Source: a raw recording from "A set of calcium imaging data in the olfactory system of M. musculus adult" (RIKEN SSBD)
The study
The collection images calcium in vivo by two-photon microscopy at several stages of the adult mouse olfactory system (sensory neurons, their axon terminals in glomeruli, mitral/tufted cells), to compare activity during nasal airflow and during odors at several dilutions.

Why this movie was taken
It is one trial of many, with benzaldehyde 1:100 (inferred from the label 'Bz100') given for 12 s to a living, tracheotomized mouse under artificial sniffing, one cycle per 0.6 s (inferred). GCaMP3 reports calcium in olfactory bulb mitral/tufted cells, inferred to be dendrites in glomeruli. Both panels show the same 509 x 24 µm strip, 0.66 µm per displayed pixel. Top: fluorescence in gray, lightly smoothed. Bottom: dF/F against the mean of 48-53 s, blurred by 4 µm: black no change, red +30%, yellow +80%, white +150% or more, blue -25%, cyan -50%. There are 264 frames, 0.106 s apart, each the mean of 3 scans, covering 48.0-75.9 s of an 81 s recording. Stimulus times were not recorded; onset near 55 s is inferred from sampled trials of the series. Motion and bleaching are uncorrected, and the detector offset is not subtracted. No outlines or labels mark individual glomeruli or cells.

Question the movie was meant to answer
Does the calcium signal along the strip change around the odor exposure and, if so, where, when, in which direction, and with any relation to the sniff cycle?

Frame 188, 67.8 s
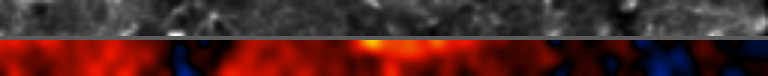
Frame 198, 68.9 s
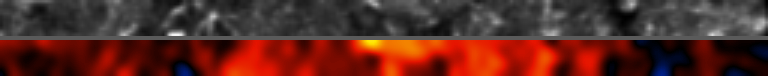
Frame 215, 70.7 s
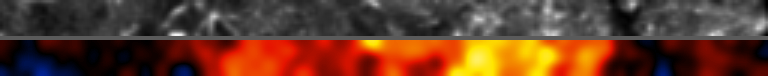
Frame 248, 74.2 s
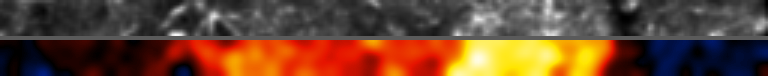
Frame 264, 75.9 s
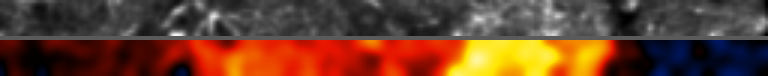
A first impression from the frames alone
Delayed re-excitation about 2 s after the last odor pulse, in the dendrites the odor had already driven hardest. Seen: after the last shared pulse at 66.9 s, calcium falls to about 6-8% and stays there for about three sniffs. It restarts near 68.9 s, passes 60% by 70.7 s and holds about 75-90% to 75.9 s. The hot spots match those seen late in the odor response, so probably the same dendrites are re-engaged. The plateau exceeds the territory's last odor pulses (about 67-80%). The notes report three repeat trials restarting within 0.2 s. Known: GCaMP3 decay alone cannot make a silent interval followed by growth. Inference: desorbing odor or a second low-concentration wave acting on recovered axons, release from adaptation, or a network after-response. The silent gap argues against simple slow washout of the original response, and the same-glomerulus location is unlike usual accounts of offset activity in odor-suppressed glomeruli.

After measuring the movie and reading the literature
Smell circuit re-fires, off-beat, after odor ends
In four of four repeats in one mouse field, the patch of smell-relay dendrites that responded most strongly to a 12-second odor falls almost silent when the odor ends, becomes active again one to two seconds later, and then peaks at nearly the opposite time in each artificial sniff; the cause is untested.

What could not be tested comes first: there is no odor or valve trace, so whether odor was truly gone after 67 s is unknown, and every trial is the same odor, dilution and field. Cause is inference; the pattern is seen.

Seen in four of four trials: when benzaldehyde stops, the mitral/tufted dendrites it drove hardest fall almost to baseline and then become active again. In the main movie the strong territory drops from 0.68 dF/F at 66.9 s to 0.053 at 68.6 s, then climbs sniff by sniff to about 0.9. First clear pulses in the four trials lie within 0.22 s, and all plateaus exceed the late-odor mean. Hot spots match the late-odor ones (correlation 0.88-0.92).

The first reading needs two changes. The gap is shorter: allowing for indicator decay, near-silence lasts one to two sniffs, not three, and calcium never fully reaches baseline. And the rebound is off-beat. Relative to late odor, the sniff phase moves by 155-174 degrees at restart and is still 124-141 degrees away by 75 s, in 4 of 4 trials, in 115 of 115 interior columns, in both panels and against two clocks. Simulating the indicator and the frame averaging gives false shifts of at most 4 degrees.

Limits of the claim: it belongs to the strong territory. The middle territory, never fully off, shifts too, but weakly. Left-middle rebounds in four of four trials without a reliable sniff phase. The right territory does not rebound, yet its faint ripple also becomes late, near where it was before odor. Rebound and off-beat ripple are therefore separable.

I favour residual odor acting on receptors recovering from adaptation, about 50%. The largest responder rebounds most, and two weak responders stay silent. Against it, published delays for weaker odor are 3-50 ms, not 210-290 ms; similar calcium levels carry different phases; and odor onset, rising from zero, is not late. Odor released from mucus during low flow could add delay. A bulb after-response with sniff-locked inhibition is the main rival and fits the dissociation above. A weak second delivery is not excluded; a repeat of the original stimulus is.

The source paper was not available and may plot these traces. The nearest opened work, PMC13066794, reports persistent OFF activity in glomeruli as an inverted ensemble. Left as new is re-firing of the hardest-driven territory in a displaced sniff phase. Imaging receptor axons with an odor sensor, and stopping airflow at 68 s, would separate the explanations.

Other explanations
(a) Bulb after-response: tonic drive or release from inhibition, with airflow-locked inhibition carving an opposite-phase ripple. About 28%. FOR: estimated modulation depth falls to about 0.33 on the plateau; left-middle rises almost without ripple, and right shows a weak late ripple without rebound, so ripple and rise can dissociate. AGAINST: the first pulses are almost fully modulated. Depth estimates above 1 at 68.4-69.6 s (1.3-1.7) show that the assumed decay is imperfect.
(b) Change of cell type, tufted to mitral dendrites in one glomerulus. About 8%; may combine with others. FOR: putative mitral cells fire later at baseline, 269 vs 150 ms. AGAINST: hot-spot map hardly changes; cells are not resolved.
(c) Second weak delivery or valve leak. About 12%. FOR: reproducible timing; no valve trace. AGAINST: not a repeat of the original stimulus, since right and far-left do not rebound. A weak contaminant is not excluded.
(d) Motion, focus, bleaching, averaging or excerpting. Under 2%.
(e) Slow GCaMP3 decay. Excluded by the dip and more than tenfold growth.

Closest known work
Nearest, PMC13066794 (opened, passages): mouse mitral/tufted glomeruli, GCaMP6f, 5 s odors. OFF activity persists, is anticorrelated with ON activity, and is attributed to release of inhibition. Same: persistent post-odor glomerular activity. Left as new: the most strongly driven glomerulus itself re-fires after a dip, in nearly the opposite sniff phase; passages read report no sniff phase.
PMC7378796 (opened): putative mitral cells advance their phase with stronger excitation, tufted cells hold theirs. Differs: during odor, about 60 ms, no post-odor rebound.
PMC4672005 (opened): dilution and adaptation both delay responses by a few to about 24 ms. Same direction, far smaller.
PMC6397952 (opened): concentration decrements excite a subset of mitral/tufted cells. Differs: single-sniff scale, not build-up over seconds.
PMC4585128 and PMC5951802 (opened): 30 s or longer odors habituate glomeruli, probably peripherally; passages read mention no post-odor rebound.
PMC6175855 (opened): no rebound in the passages read.
PMC3578271 (abstract only): juxtaglomerular neurons code odor offset.
A mitral-cell odor 'afterimage' is known to me from memory; the title search did not find it.

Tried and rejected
Averaging: simulated rebounds with unchanged phase, put through GCaMP decay (0.25-0.5 s), 0.106 s averaging and the same fit, give false shifts of at most 4 deg; a true 142 deg switch is recovered as 132-142 deg. Excerpting: frames are continuous and the sniff clock keeps phase; the excerpt hides only what follows 75.9 s. Blur: the grey panel has only light smoothing and agrees. Projection: none stated; one narrow strip, so neuropil or light spread into the right territory's weak ripple is not excluded. Display clipping: affects the colour panel early in odor, not the rebound. Motion: at most 0.5 px (0.3 um) in the right territory; a 1-1.7 px shift in the x 165-215 crop, which follows neighbours lighting up, falls to 0.45-0.7 px at the plateau. Clock: the x 165-215 dendrites themselves rise by about 0.14 after odor, but their phase stays within -17 to +15 deg. Noise: rebound ripple exceeds off-frequency amplitude about fourfold or more. Grey amplitudes are larger than colour values (black level unknown), so colour values are quoted.

